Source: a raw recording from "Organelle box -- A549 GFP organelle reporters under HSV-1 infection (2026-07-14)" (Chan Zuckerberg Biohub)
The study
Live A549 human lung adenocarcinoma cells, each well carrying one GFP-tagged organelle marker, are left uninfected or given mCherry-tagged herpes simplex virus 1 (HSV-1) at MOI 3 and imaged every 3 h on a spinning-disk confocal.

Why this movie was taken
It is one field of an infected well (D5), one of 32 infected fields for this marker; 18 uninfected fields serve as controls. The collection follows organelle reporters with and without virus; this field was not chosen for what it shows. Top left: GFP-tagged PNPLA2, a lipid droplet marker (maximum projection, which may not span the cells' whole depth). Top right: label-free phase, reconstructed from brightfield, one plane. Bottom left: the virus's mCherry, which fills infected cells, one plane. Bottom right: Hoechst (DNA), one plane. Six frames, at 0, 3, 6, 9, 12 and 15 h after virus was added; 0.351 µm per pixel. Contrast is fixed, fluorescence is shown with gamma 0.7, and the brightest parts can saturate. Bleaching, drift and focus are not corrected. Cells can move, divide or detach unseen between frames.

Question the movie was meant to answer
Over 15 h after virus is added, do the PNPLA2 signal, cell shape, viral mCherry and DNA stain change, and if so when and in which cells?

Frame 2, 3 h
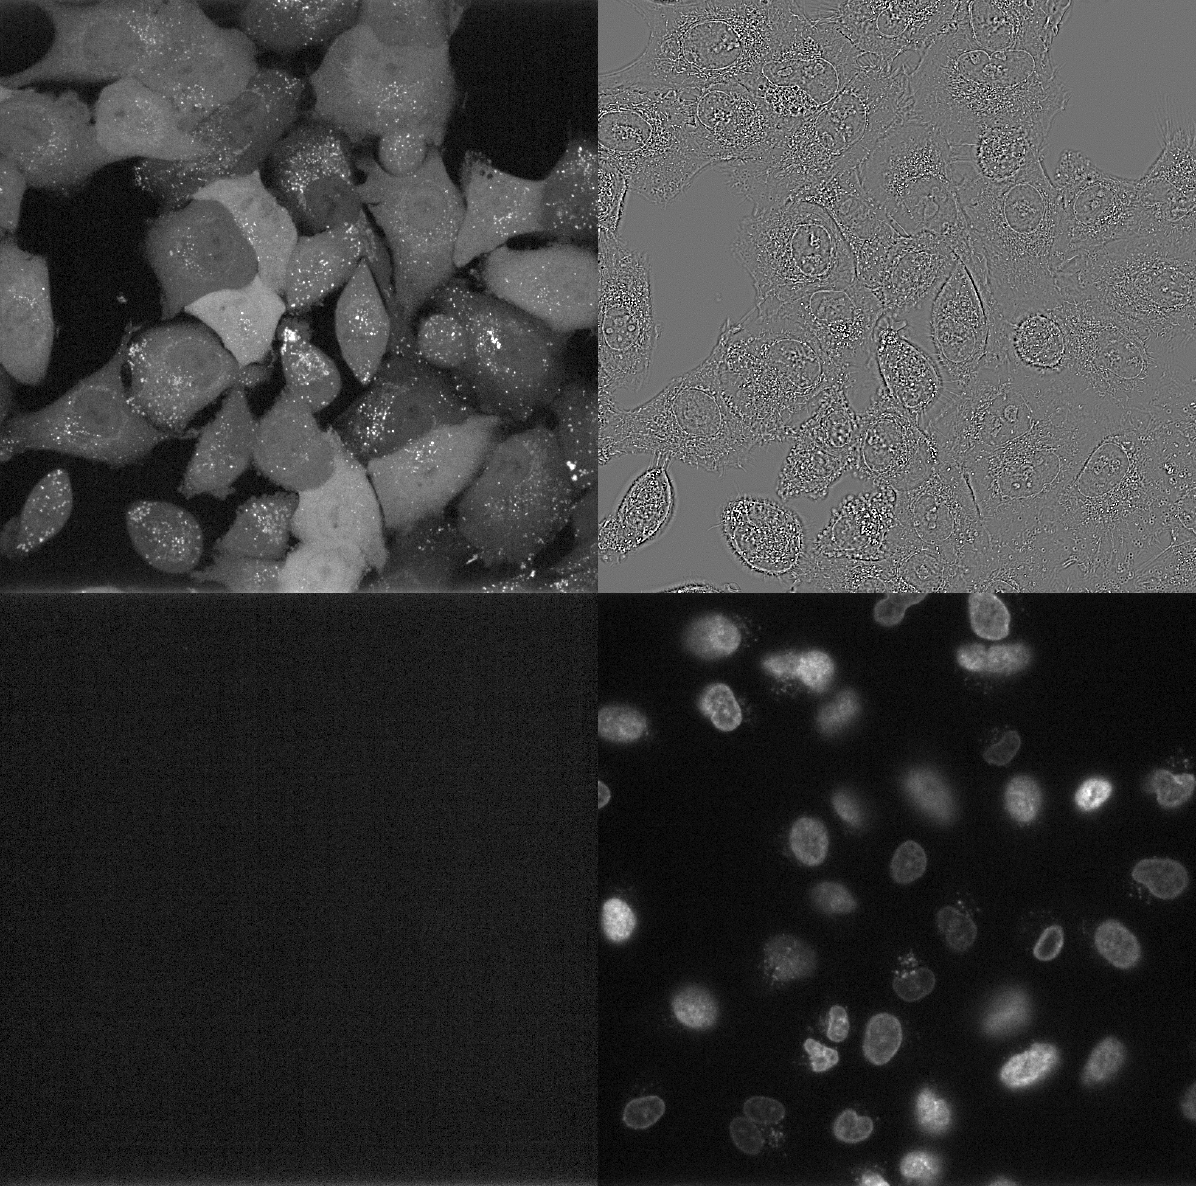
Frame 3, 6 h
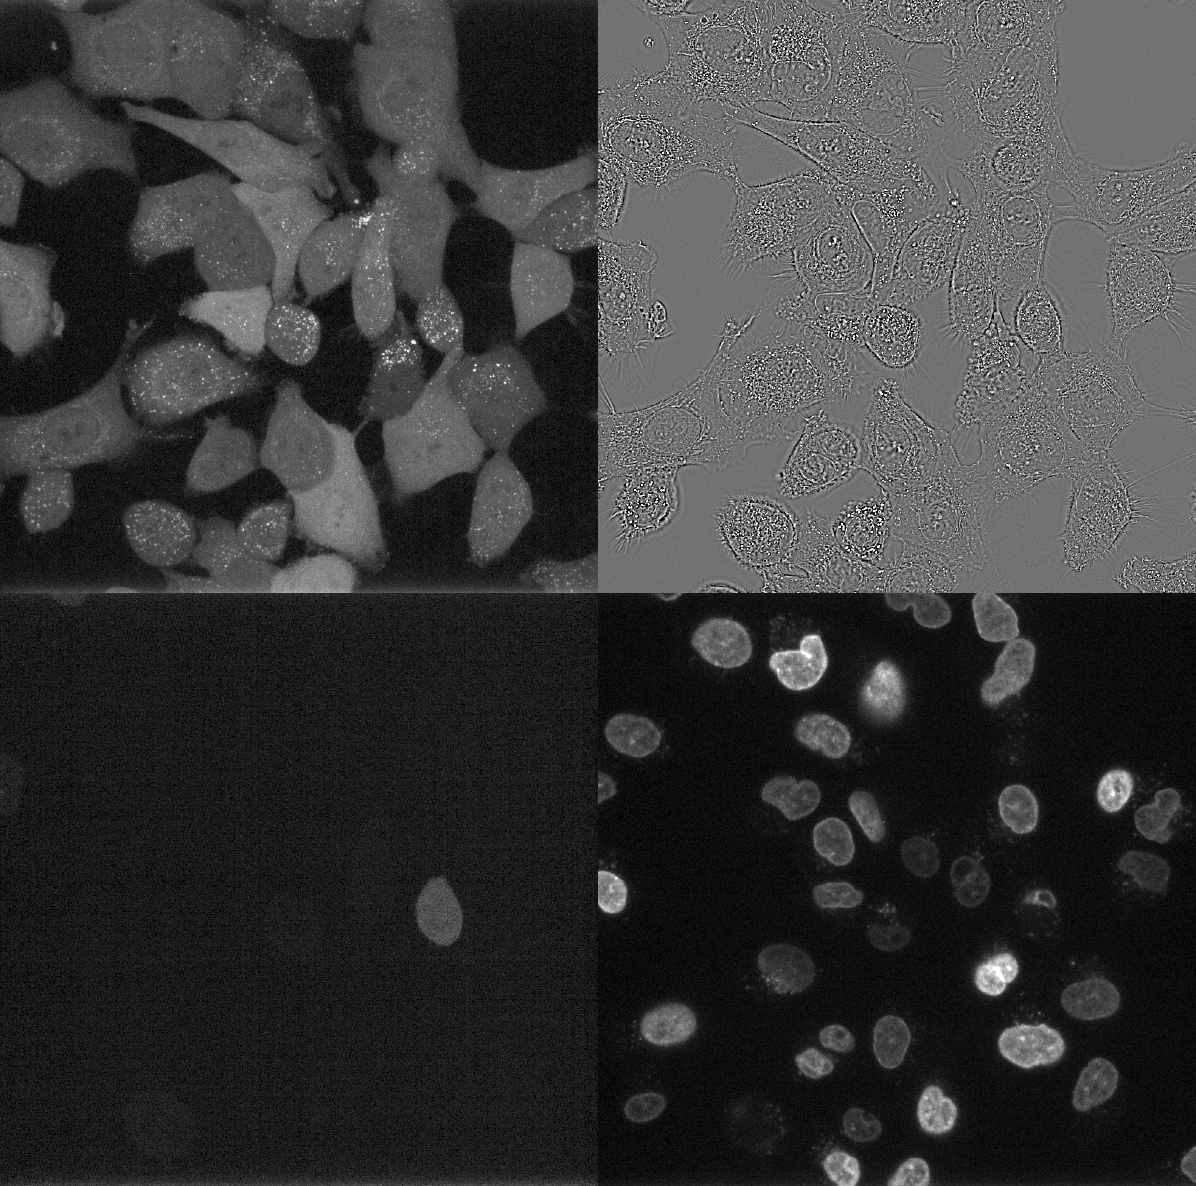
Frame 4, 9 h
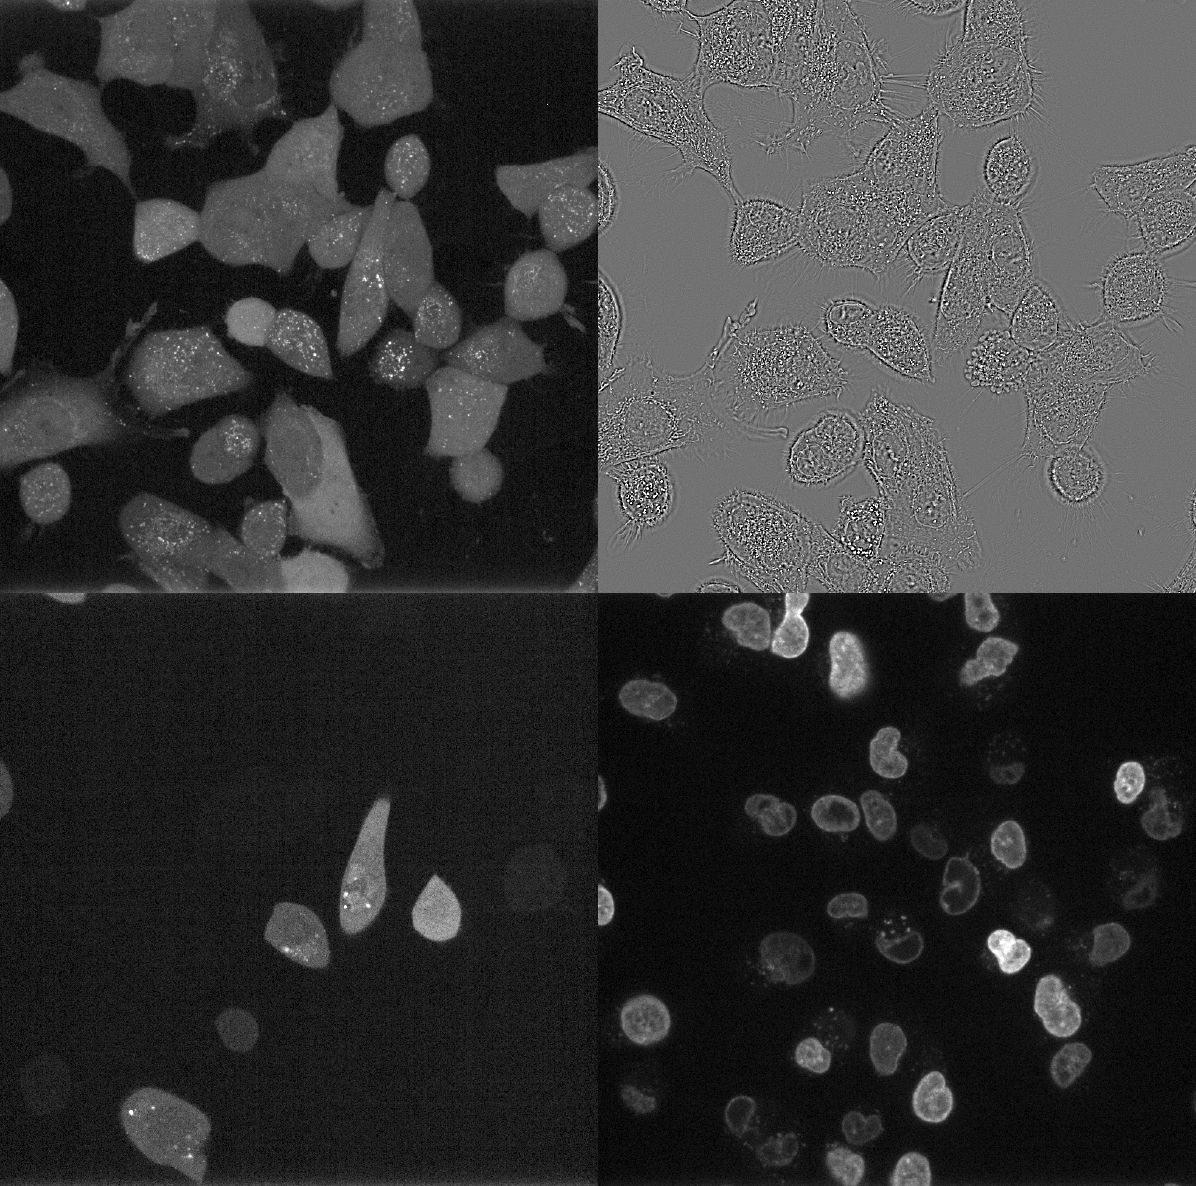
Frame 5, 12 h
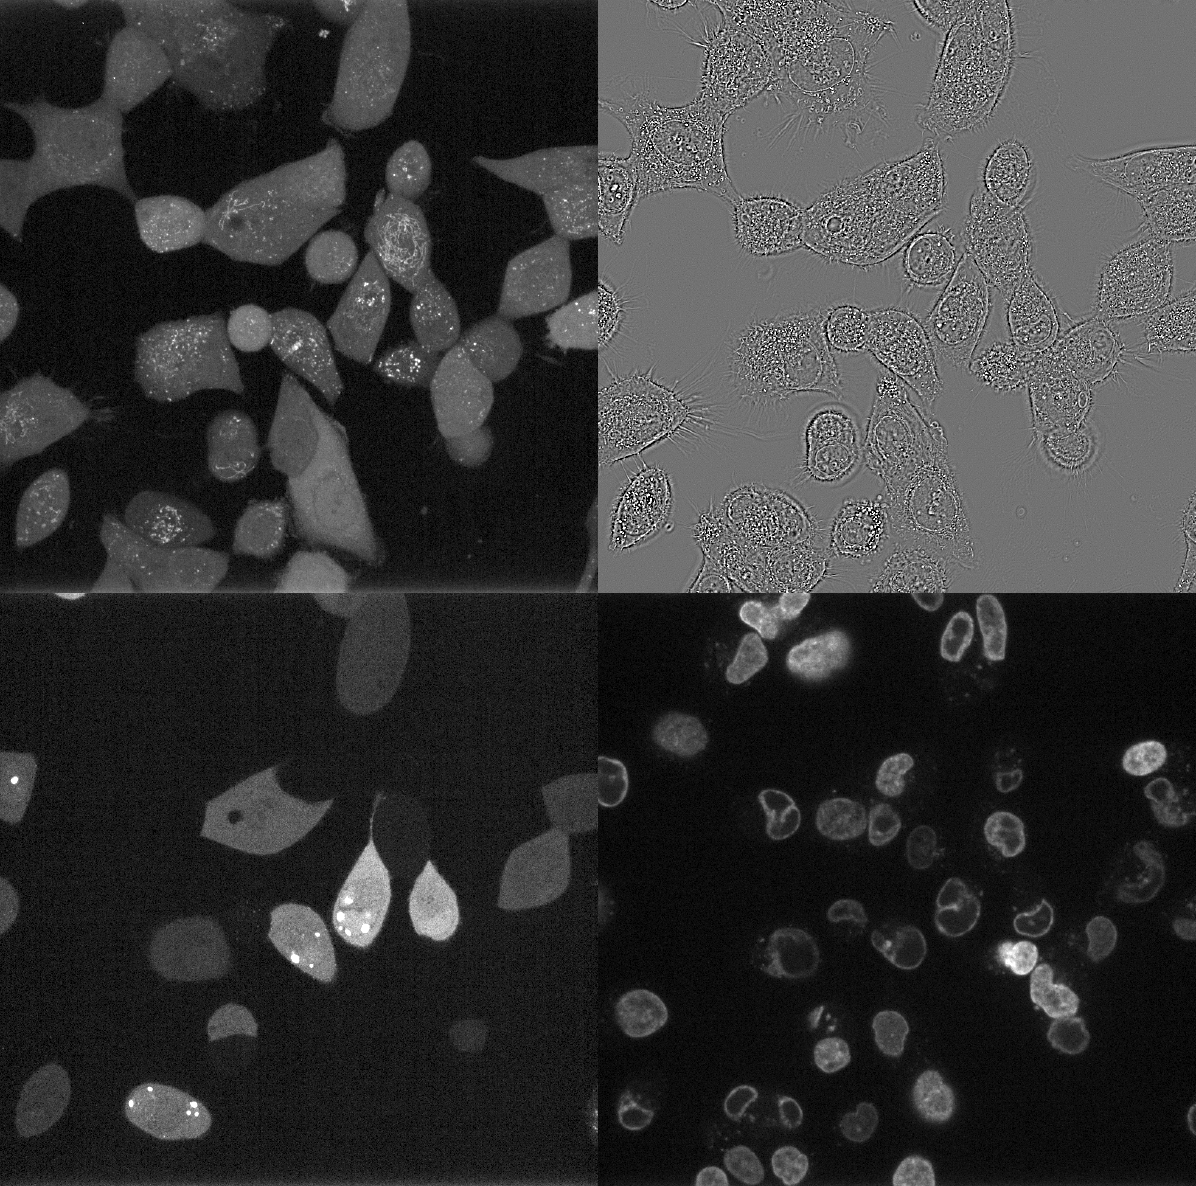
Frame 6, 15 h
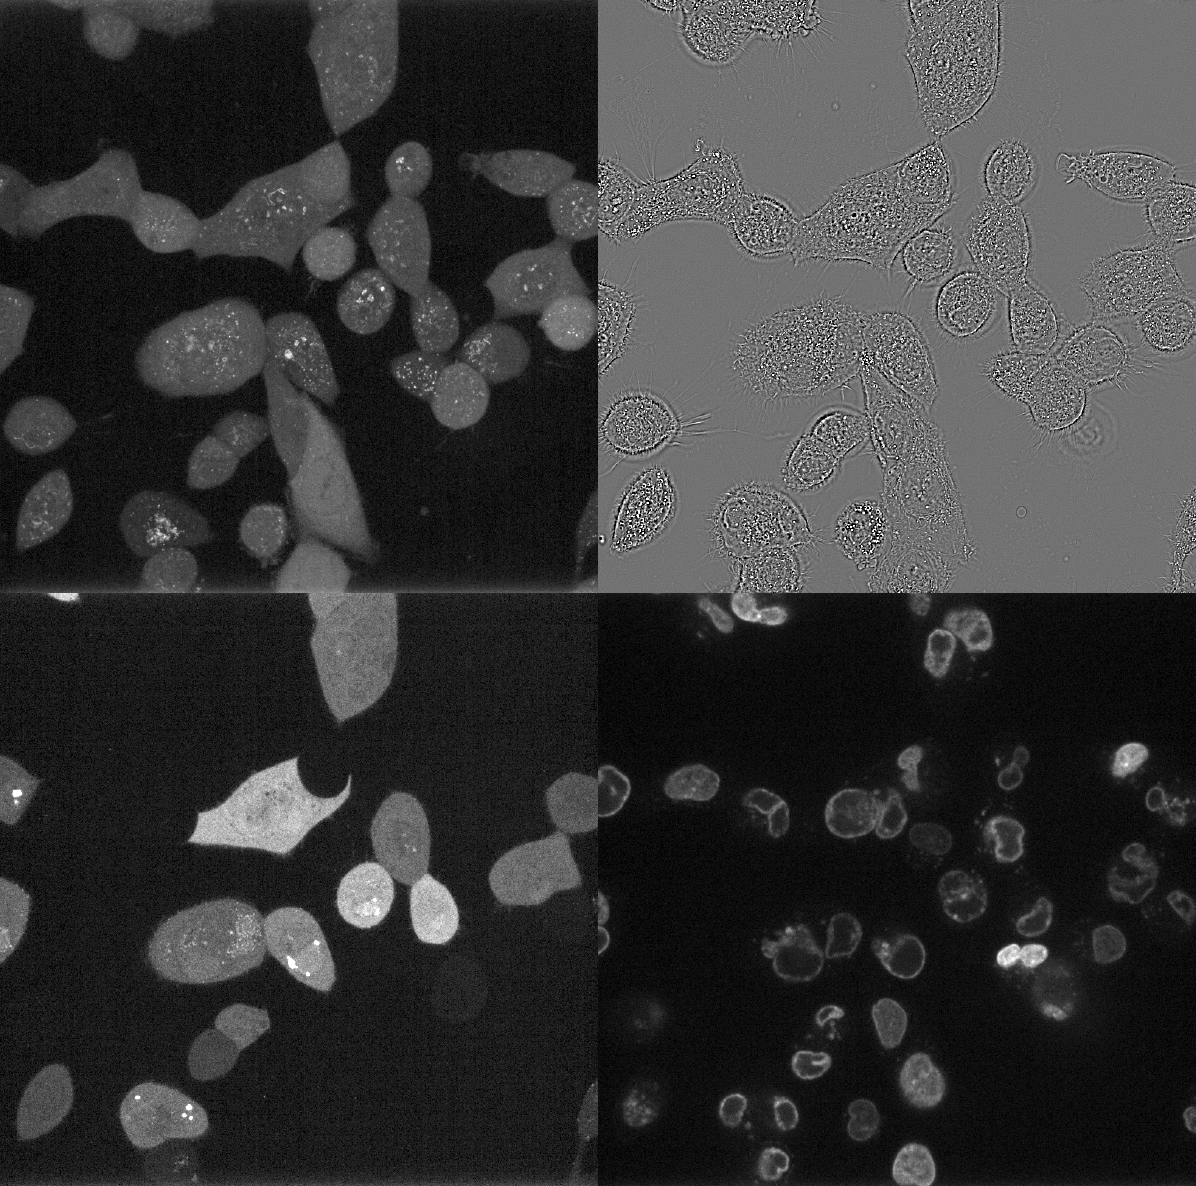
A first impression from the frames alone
PNPLA2 briefly forms coarse strands, some wrapped around the nucleus, as viral mCherry rises. Seen: at 9 h these cells hold scattered puncta or haze. At 12 h PNPLA2 lies in coarse strands, curled around the nucleus in the oval cell and angular in the large cell. By 15 h both have returned to puncta, clumps or haze. In both, mCherry climbs from near background or low to strong between 9 and 15 h, so the strands fall in the onset window. Established: PNPLA2 normally sits on droplets and in cytosol. Inference: newly made droplets may align along ER or cytoskeleton, or PNPLA2 may bind a remodelled ER or nuclear-envelope membrane as viral expression accelerates. Against a simple viral cause, a mCherry-dark cell also has a curled array at 15 h, and uninfected cells have finer curved arrays.

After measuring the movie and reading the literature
Fat-droplet enzyme forms threads in herpes-infected cells
In a few cells of herpes-infected wells, a tagged enzyme that normally marks fat droplets shows up as long curved or branched threads, usually for one or two 3-hourly frames and in some cells close to when viral fluorescence first appears; none were scored in 80 uninfected patches, but what the threads are, and whether the virus causes them, is untested.

What the threads are, and whether the virus causes them, is untested: the movies carry no tubulin, ER, mitochondrial or droplet dye, and no mock-inoculum control.

PNPLA2, the lipase that starts triglyceride breakdown, normally sits on droplets and in the cytosol. Both named cells show something else. At 9 h they hold dots or haze; at 12 h one is filled by a mesh of curved threads round its nucleus and the other has a branched tuft; at 15 h the mesh is gone, while the tuft leaves a hooked strand. The longest connected ridge goes 5.6, 219.7, 7.7 µm and 4.6, 61.1, 23.2 µm. Projection can fuse structures from different depths and inflate those lengths, but is unlikely to create smooth isolated strands while neighbours stay dotted.

Coarse threads occur in all four infected fields viewed, from two wells. In shuffled patches I called them in 8 of 100 infected (7 distinct cells) and 0 of 80 uninfected. I had already seen the fields, patches are not independent, the field-level comparison is 4 of 4 against 0 of 2, and adding doubtful patches gives 12 against 3. Uninfected cells have fine faint strands. Automatic whole-field scores could not distinguish threads from dense droplets.

Most threads are short-lived: the ridge falls below half by the next frame in 5 of 7 measured cells, but one barely changes, another falls only to 63%, and a further cell's strands disappear and recur.

The link to viral onset is a hint. In 9 of 11 measured cells threads fall in the first mCherry-positive frame or the one before, 8 of 11 with a strict cut-off. Those cells were picked for their threads. At 12 h, 7 of 10 (strictly 6 of 10) are in the window against about 37% expected. Against it, only 3 of the 7 cells from the shuffled set were in the window, the other four being strongly positive, and two measured cells stayed dark to 15 h. mCherry is a single plane, so dark is not proof of no expression.

HSV-1 is known to bundle microtubules round the juxtanuclear region and, through ICP0, to disperse them into bodies, which would fit lines followed by clumps. Branches suit ER, and elongated perinuclear mitochondria are documented too. The nearest paper I opened, on ICP0 and microtubules, concerns neither PNPLA2 nor droplets; PNPLA2 threads in infected cells are what is left as new after nine searches. The record has no paper.

Next: score all 32 infected and 18 control fields blind, aligned to each cell's onset; then image every 5-10 min with tubulin, ER, mitochondrial and droplet markers, with and without nocodazole.

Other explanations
1. ER tubules or ER-derived tubes labelled by PNPLA2 (about 30%). For: branches and Y-junctions (D5_7 at 12 h); PNPLA2 reaches droplets through GBF1/COPI (PMC3138737, abstract); rigid ER tubes form under thermal or metabolic stress (PMC13081923, abstract). Against: no obvious continuous nuclear-envelope ring in most thread cells. Test: ER marker, not available.
2. Elongated perinuclear mitochondria carrying PNPLA2 or lined with droplets (about 20%). For: HSV-1 lengthens and branches mitochondria near the nucleus (PMC9262197, PMC11045090). Against: those changes are reported up to late times, while most threads here fade in 3 h; E's persistence fits this rival better. Test: mitochondrial dye, not available.
3. Stress, rounding or dying neighbourhood rather than viral expression itself (about 10% as the whole explanation; compatible with 1 and 2). For: two dark thread cells, a rounded thread cell (E), fine strands in a control. Against: 0/80 control patches. A mock-inoculum or inactivated-virus control is missing.
4. Artefact (under 5%). The GFP maximum projection can merge droplets or strands from different depths into one mesh and so inflate ridge lengths, but is unlikely to make the smooth, isolated strands of the large cell. Cell rounding could crowd structures in projection. mCherry is one plane, so an elevated cell may look dark when it is not. Saturation is about 0.01% of pixels in the thread frame. Neighbours stay dotted, against focus or scaling.

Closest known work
Nearest opened: PMC2882321 (passages read). GFP-ICP0 transiently accumulates in linear cytoplasmic structures in HSV-1-infected Vero cells; RING-mutant ICP0 marks tubulin bundles round the nucleus, wild type disperses tubulin to globular bodies. Same: transient lines, then bodies. Differs: viral protein and tubulin, not PNPLA2 or droplets. What is left as new: PNPLA2 itself in coarse threads in infected cells.
PMC7948757 (passages read): microtubules form thick bundles round the juxtanuclear region between stages 2 and 3 in HFF cells. Same: ordered by each cell's own stage. Differs: no PNPLA2 or droplet result in the passages read.
PMC9262197 (passages read): droplets transiently larger early, mitochondria elongated and branched. Differs: droplet size, not threads; no PNPLA2 in the passages read.
PMC11045090 (passages read): elongated perinuclear mitochondria to 8-12 h. Differs: no PNPLA2 in the passages read.
Not opened, abstract or opening only: PMC4446796 (droplets on detyrosinated microtubules in starvation), PMC8280141 (droplet induction by viruses), PMC3138737 and PMC3669214 (PNPLA2 targeting), PMC13081923 (ER rods).

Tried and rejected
Three whole-field ridge or continuity measures: droplet-rich cells, including 0 h and control cells, score as high as threads, so they cannot show presence or absence. The first script returned nothing. Rejected: that both named cells fully return to puncta by 15 h; that threads always coincide with mCherry onset; that all threads are transient. The first version of this report left out the C5_1 cell whose strands recur and the late mCherry state of four of the seven shuffled-set cells; both are now counted.

